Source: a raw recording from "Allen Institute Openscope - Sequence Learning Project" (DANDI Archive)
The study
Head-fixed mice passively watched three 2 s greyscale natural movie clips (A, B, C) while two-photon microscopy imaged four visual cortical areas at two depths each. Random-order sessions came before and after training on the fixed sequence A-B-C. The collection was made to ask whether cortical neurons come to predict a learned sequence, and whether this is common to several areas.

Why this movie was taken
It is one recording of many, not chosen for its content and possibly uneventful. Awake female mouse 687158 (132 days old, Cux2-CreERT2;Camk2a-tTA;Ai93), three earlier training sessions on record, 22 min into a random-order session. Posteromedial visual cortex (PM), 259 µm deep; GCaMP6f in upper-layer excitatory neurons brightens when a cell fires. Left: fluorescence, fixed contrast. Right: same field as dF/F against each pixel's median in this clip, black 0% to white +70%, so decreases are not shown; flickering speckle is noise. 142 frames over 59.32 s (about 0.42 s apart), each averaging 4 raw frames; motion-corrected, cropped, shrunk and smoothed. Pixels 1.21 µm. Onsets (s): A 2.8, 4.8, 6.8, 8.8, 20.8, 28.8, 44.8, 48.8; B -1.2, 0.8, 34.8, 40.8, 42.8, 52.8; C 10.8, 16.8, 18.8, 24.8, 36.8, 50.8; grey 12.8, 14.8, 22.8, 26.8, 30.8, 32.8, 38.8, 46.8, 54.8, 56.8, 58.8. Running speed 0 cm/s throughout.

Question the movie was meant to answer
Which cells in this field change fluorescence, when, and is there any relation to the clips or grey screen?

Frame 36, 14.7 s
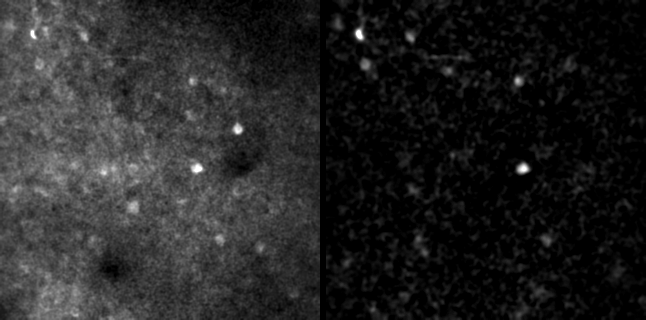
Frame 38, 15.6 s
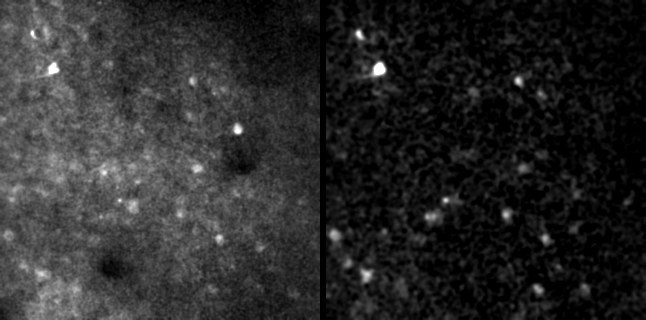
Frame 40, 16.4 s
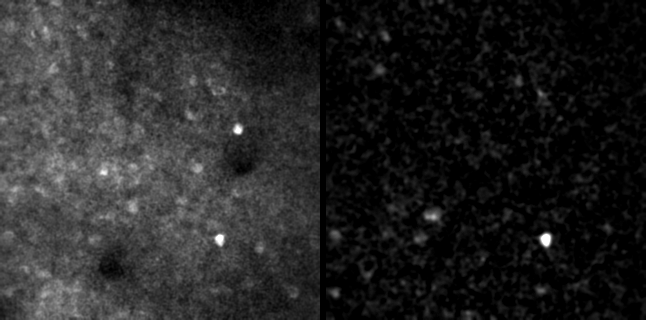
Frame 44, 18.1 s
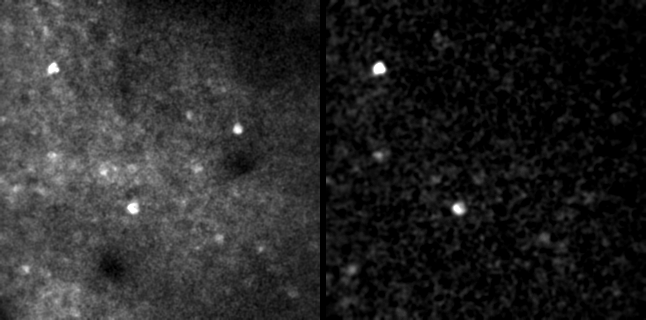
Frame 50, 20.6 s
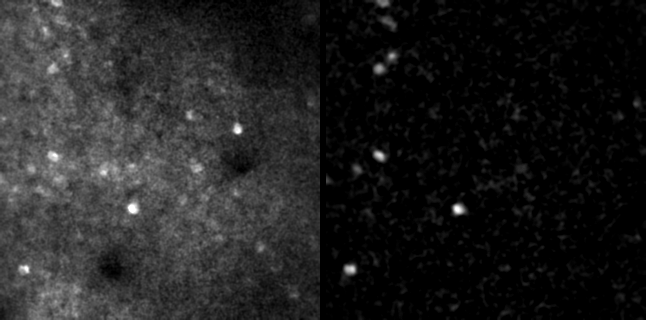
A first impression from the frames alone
Three neurons each give a run of three bursts about 2 s apart, in step with the presentation cadence but across different stimuli. Seen: the late-A soma fires at 8.0-8.4, 10.1-10.5 and 12.2-12.6 s, through A, A and C. The soma beside the dark patch bursts at about 8.8, 10.9 and 12.6 s, at the A-A, A-C and C-grey boundaries. The other upper-left soma fires near 15.6, 17.7 and 19.8 s, through grey, C and C. Each cell keeps its own phase within the 2 s slot for three consecutive slots, then stops or changes; the late-A cell stays raised into grey. One of the third cell's bursts falls 0.8 s into a grey slot that had no visible onset, so the image alone does not set its timing. Inference: the cells could carry an internal or learned 2 s rhythm, sit in a slow excitability cycle near 0.5 Hz, or line up by chance. The notes treat these bursts as clip-related or spontaneous and do not consider a cadence.

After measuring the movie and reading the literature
Three neurons fire three times, two seconds apart
In one minute of recording, three nerve cells in a mouse's visual cortex really did each flash three times about two seconds apart, but the flashes slipped against the two-second film schedule, and the recording cannot tell repeated answers to the films from a slow rhythm of the cells themselves.

What would decide this question, a recording without the 2 s cadence, the full session and pupil traces, is not available here, so the cause stays open.

The bursts are seen. All three named somata give transients of 0.5-0.9 dF/F in a field that moved no more than 0.2 px. Late-A fired near 8.2, 10.2 and 12.5 s, the cell by the dark patch near 8.8, 10.9 and 12.9 s, the third at 15.5, 17.8 and 19.8 s. Intervals average 2.13 s (sd 0.15); phase slips about 0.3 s in two of the cells, and the last event of the first two is a longer compound burst. Averaging to 0.42 s frames tidies the spacing, since any true interval of 1.8-2.3 s reads as 4-6 frames, and a 59 s excerpt gives each cell only one run.

Counts across the field cut both ways. Five of 82 active cells have such a run. Intervals near 2 s exceed jittered data, with the best lag at 5 frames even after correction over lags (p at most 0.003); without the named cells p is 0.055. One of five other movies, a post-training session of the same mouse, also has an excess, but at 1.7 s; four have none, including this mouse before training and the other motionless mouse. The null ignores shared drive, and shared drive exists: late-A and dark-patch traces correlate at 0.60.

Against a timer, the population shows no 2.0 s phase lock, although differing phases could hide one, and the runs stop while the cadence continues. Near-2 s pairs also favour repeats of the same stimulus, 9 of 15 here against a third expected, and likewise in three of the four other movies where this could be tested. That is what clip responses would leave. Late-A itself answers 6 of 8 A clips and no B, but its preference is not significant once all ROIs are counted, and the third cell's grey, C, C run has no clip explanation.

I favour bouts of firing inherited partly from repeated clips and partly spontaneous (58%), over an intrinsic slow cycle (25%) and a learned or entrained rhythm (10%). Mechanism is inference throughout, and nothing here extends beyond these cells and movies.

The record reports nothing on this and I found no paper for the dataset. The nearest opened work, timed and variable movie responses in V1 (PMC8397750), covers the clip-driven part. What remains unprinted, as far as I searched, is a handful of off-clip runs in one minute of PM.

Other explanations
1. Intrinsic slow excitability near 0.5 Hz (about 25%). For: points (a), (b) and (d) above; mean interval 2.13 s; slipping phase; the peak differs between movies (5 and 4 frames), which a fixed cadence should not give. Against: 0 of 4 other movies show it, among them the other motionless mouse (other3, 3 against 2.5-2.8); same-stimulus pairs are over-represented. No cadence-free block to separate it from rival 2.
2. Learned 2 s rhythm or entrainment to the cadence (about 10%). For: bursts cross stimulus types; excess in 2 of 2 post-training and 0 of 1 pre-training movies of this mouse (other4, 6 against 6.6). Against: no 2.0 s population lock, drift, runs stop, other6 peaks at 1.7 s, no excess in three other mice with training. Contrasts are weak: different fields, depths and running. Different preferred phases would hide from the population test, not from the interval test.
3. Pure visual drive of all three cells (about 6%). Fits late-A only in part; fails for the third cell.
4. Artefact (under 1%): motion, splice and display excluded in a check. Averaging cannot create the bursts but does tidy their spacing: true intervals of 1.8-2.3 s all read as 4-6 frames.

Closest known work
Nearest, opened: PMC8397750 (passages), V1 L2/3 responses to repeated natural movies are sparse, precisely timed episodes (mean about 0.6 s) of variable gain. Same: timed, unreliable clip responses like the late-A cell's. Differs: V1; no off-clip bursts or between-clip runs.
PMC10849505 (opened passages): V1 L2/3 after ABCD training; activity raised at an omitted element and timed within grey; grey peaks were present at baseline, so not called learned. Differs: V1, gratings, 250 ms elements, trial averages.
PMC10070758 (opened passages): ~0.4 Hz LFP cycles of varying length in awake rat prefrontal cortex and hippocampus, phase-locked to task events; its discussion cites CA1 cells firing in cycles singly or in groups of two or three. Similar timescale; different area, species and measure.
PMC5444901 (abstract only): up/down transitions in quiet wakefulness; a lead only.
Left as new: at most, short runs near 2.1 s in 5 PM cells of one clip, across stimuli in some of them.

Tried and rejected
Stricter event threshold (0.25 dF/F): triples fall to 2 cells against 0.5-0.9, p 0.06-0.19; pairs 8 against 4.5, p 0.053. Rayleigh scan 1.4-3.0 s: no consistent 2.0 s peak; other2 reaches 0.33 (n 49), so the test can find locking. Triples scanned over 3-15 frames: the main excess is centred on 4-6. Four response windows for late-A: same result. Positive control: five synthetic 2 s cells added to the main data without the named cells were detected (24 against 9.7). The fixed-order A-B-C movie gave only a weak 6 s excess (9 against 5.6, p 0.08), so the interval test is not very sensitive. A first version of that script failed. My earlier draft called the rhythm 'not supported' and leaned on the late-A p value of 0.0008; a check showed that value to be uncorrected and the interval excess to be sturdier than I had said, so both were changed.

